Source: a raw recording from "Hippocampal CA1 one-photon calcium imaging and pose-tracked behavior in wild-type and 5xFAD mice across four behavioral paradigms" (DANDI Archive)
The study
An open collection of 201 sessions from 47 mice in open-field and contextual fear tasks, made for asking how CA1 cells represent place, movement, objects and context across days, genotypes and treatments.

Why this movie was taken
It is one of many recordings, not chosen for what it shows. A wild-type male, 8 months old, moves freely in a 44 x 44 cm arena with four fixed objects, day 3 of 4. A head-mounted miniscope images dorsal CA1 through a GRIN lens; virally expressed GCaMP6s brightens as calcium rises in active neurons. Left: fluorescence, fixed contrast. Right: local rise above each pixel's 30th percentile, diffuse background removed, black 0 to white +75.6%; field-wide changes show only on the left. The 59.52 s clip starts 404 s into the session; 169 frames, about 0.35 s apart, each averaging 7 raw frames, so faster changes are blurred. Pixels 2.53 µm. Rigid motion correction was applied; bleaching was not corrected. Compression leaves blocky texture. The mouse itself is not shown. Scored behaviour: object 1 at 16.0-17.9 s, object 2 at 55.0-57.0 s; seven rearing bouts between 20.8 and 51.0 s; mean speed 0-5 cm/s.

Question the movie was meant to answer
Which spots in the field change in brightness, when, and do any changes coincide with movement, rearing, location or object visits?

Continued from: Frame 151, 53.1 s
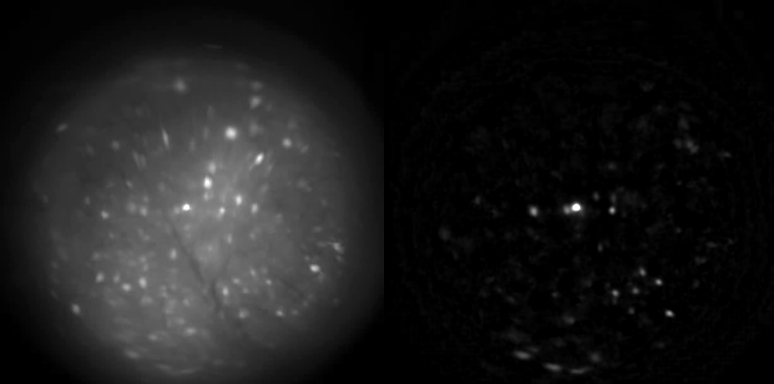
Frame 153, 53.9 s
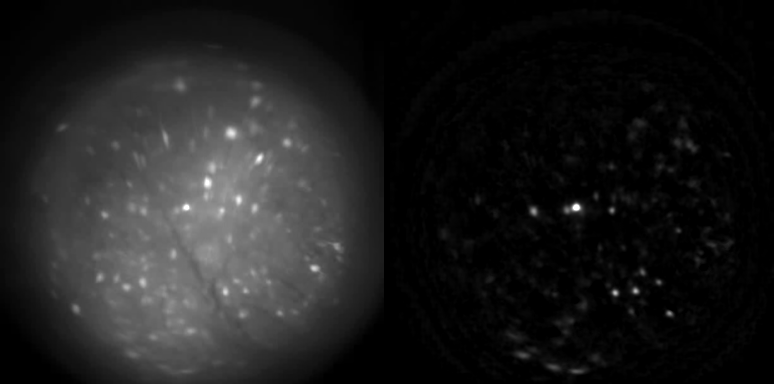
CA1 passes activity between close neighbours in the small group beyond the vessel fork. Two cells on the side of the group nearer the fork gain calcium by 53.5 s and are its brightest members by 53.9 s, with both also clearer in raw fluorescence. Meanwhile one of the two cells that led the group at 53.1 s dims clearly and the other slightly, as does the far lower-margin cell. The rise within one or two frames fits fresh bursts, while the dimming cells have probably slowed or stopped firing. Focus alone would not easily raise some cells and lower others so close together, which makes spiking more likely than my last caution implied for this group.

The strong mid-field cell stays high, probably through continued spikes plus slow GCaMP6s decay, while its weaker companion beyond it dims further. Hazy patches grow in the upper field and streaks at the side margin, where neuropil or a focus shift is as likely as firing.

The field-wide haze has brightened by about 10% since 53.1 s, as the mouse, now along the wall, picks up speed after a nearly still stay in the corner. The same pairing of movement and haze occurred near 16 s, which fits neuropil activity that rises with movement. Object 2 is not scored until 55.0 s, so the local handover may reflect the changing place, but that is untested.

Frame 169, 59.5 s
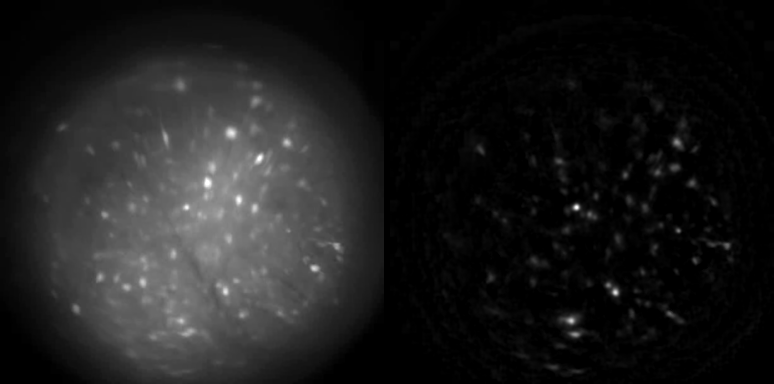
CA1 recruits cells in two waves, one just before the object 2 visit (55.0-57.0 s) and another as it ends. In the first, a lower-field cell across the vessel from the fork group, the same source that rose near 43.9 s, climbs from 54.2 to 55.6 s and remains raised to the end, suggesting repeated spikes. Beyond the weaker mid-field companion, another cell peaks near 55.5 s and fades by 57.7 s, consistent with a brief burst. Both are rising before the bout is scored, and the first outlasts it, so approach, place or speed could explain them as well as the object.

Between 56.7 and 57.4 s two upper mid-field cells and a small one beyond the fork switch on and then fade over about two seconds, shaped like separate bursts. The mouse entered the centre zone at 56.0 s, so leaving the object and a new place are both possible triggers.

The strong mid-field cell loses calcium gradually, as firing slows, with a small rise at 57.0 s. Near the fork, one earlier group member dims, then rebrightens by 58.5 s beside a smaller neighbour, probably firing again after the visit.

A flat band rises below the lower-field cell in step with the second wave and fine side-margin processes sharpen, so movement or focus may contribute there and to the weakest upper signals.

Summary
CA1 cells, probably mostly pyramidal, carry activity in sparse, shifting subsets. Spikes admit calcium, GCaMP6s brightens, and slow clearance stretches each event over seconds. From about 1 to 16 s, lower-field cells joined one after another into a growing ensemble, several staying raised for many seconds, probably through repeated spikes; parts of it were already fading before object 1 (16.0-17.9 s). From 19 to 37 s, membership turned over in bursts, including strong lower-field firing near 24-25 s, a cluster at 26-27 s and a cell between the vessel fork's arms near 33 s. One soma beside the vessel stem burst at least five times (about 10.3, 12.4, 16.3, 26.6 and 35.8 s). Scattered bursts followed at 39-44 s. Three mid-field cells led near 50 s, one peaking near 51.7 s. Small groups beyond the fork and across the vessel dominated the end. The field-wide haze fell by over a quarter when the mouse lingered in a corner and recovered when it moved. Local inhibition and changing CA3 and entorhinal input could produce the handovers, but neither was measured.

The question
The movie answers this partly. Which cells changed, and when, is clear for the strong ones. Movement: mean haze in 2 s steps followed speed (r = 0.70, higher than for any time-shifted alignment), and three other moving wild-type mice gave 0.66-0.72. The haze also varied in this mouse while nearly still the next day, so speed is not its only driver, and blood flow or arousal could contribute. Rearing: strong single-cell rises were about 2.5 times as frequent within 0.7 s of the seven bout starts as elsewhere (1.8 against 0.7 per frame). The excess was clear for the bouts at 20.8, 23.2, 26.8 and 40.4 s, not for those at 33.1 and 49.0 s. Many rises preceded the scored start, and mostly different cells took part. Abrupt falls were not more frequent there, so focus shifts are an unlikely sole cause, but this is one clip and place changed too. In other work, rats needed dorsal hippocampal activity during rearing for accurate spatial memory [PMC10105745]. Location: a lower-margin cell fired near 11, 42 and 49 s, each time with the mouse in a corner, but which corner is unknown. Objects: each was visited once. The stem soma jumped at object 1 but also burst elsewhere, and near object 2 two cells were rising before 55.0 s, so no object response is established. Weak, upper-field and lower-margin signals may reflect focus, movement or slow bleaching.

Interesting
1. Calcium signals here are slow: isolated events took a median of about 3 s to halve, and the strongest about 6 s, longer than the 1.8 s average reported for virally delivered GCaMP6s in behaving mouse cortex [PMC4177405]. A long glow therefore need not mean long firing. The stem soma, bright at both 16.3 and 28.0 s, decayed between separate bursts that fell in a corner, by the wall and in the centre zone, which argues against one lingered-in place field. Fairly sure. Test: deconvolve its trace and compare with tracked position and head direction.

2. Rearing starts gather new onsets, yet different cells answer each bout. One mid-field soma rose near three of them (26.8, 30.9 and 49.0 s), in the centre zone and later in a corner. Sure of the timing, unsure of the meaning, since one such cell could arise by chance among so many. Test: pool all rearing bouts across sessions, with place and head angle matched.

3. Several upper-field cells stay bright in raw fluorescence from 0.0 to 59.5 s, changing by no more than about a fifth, and the brightest are at the same places, again bright, the next day. That favours high indicator expression or raised resting calcium over a passing bout of firing, though steady firing hidden by the baseline is not excluded. Sure of the pattern, unsure of the cause. Test: two-photon imaging for nuclear filling, a sign of overexpression.

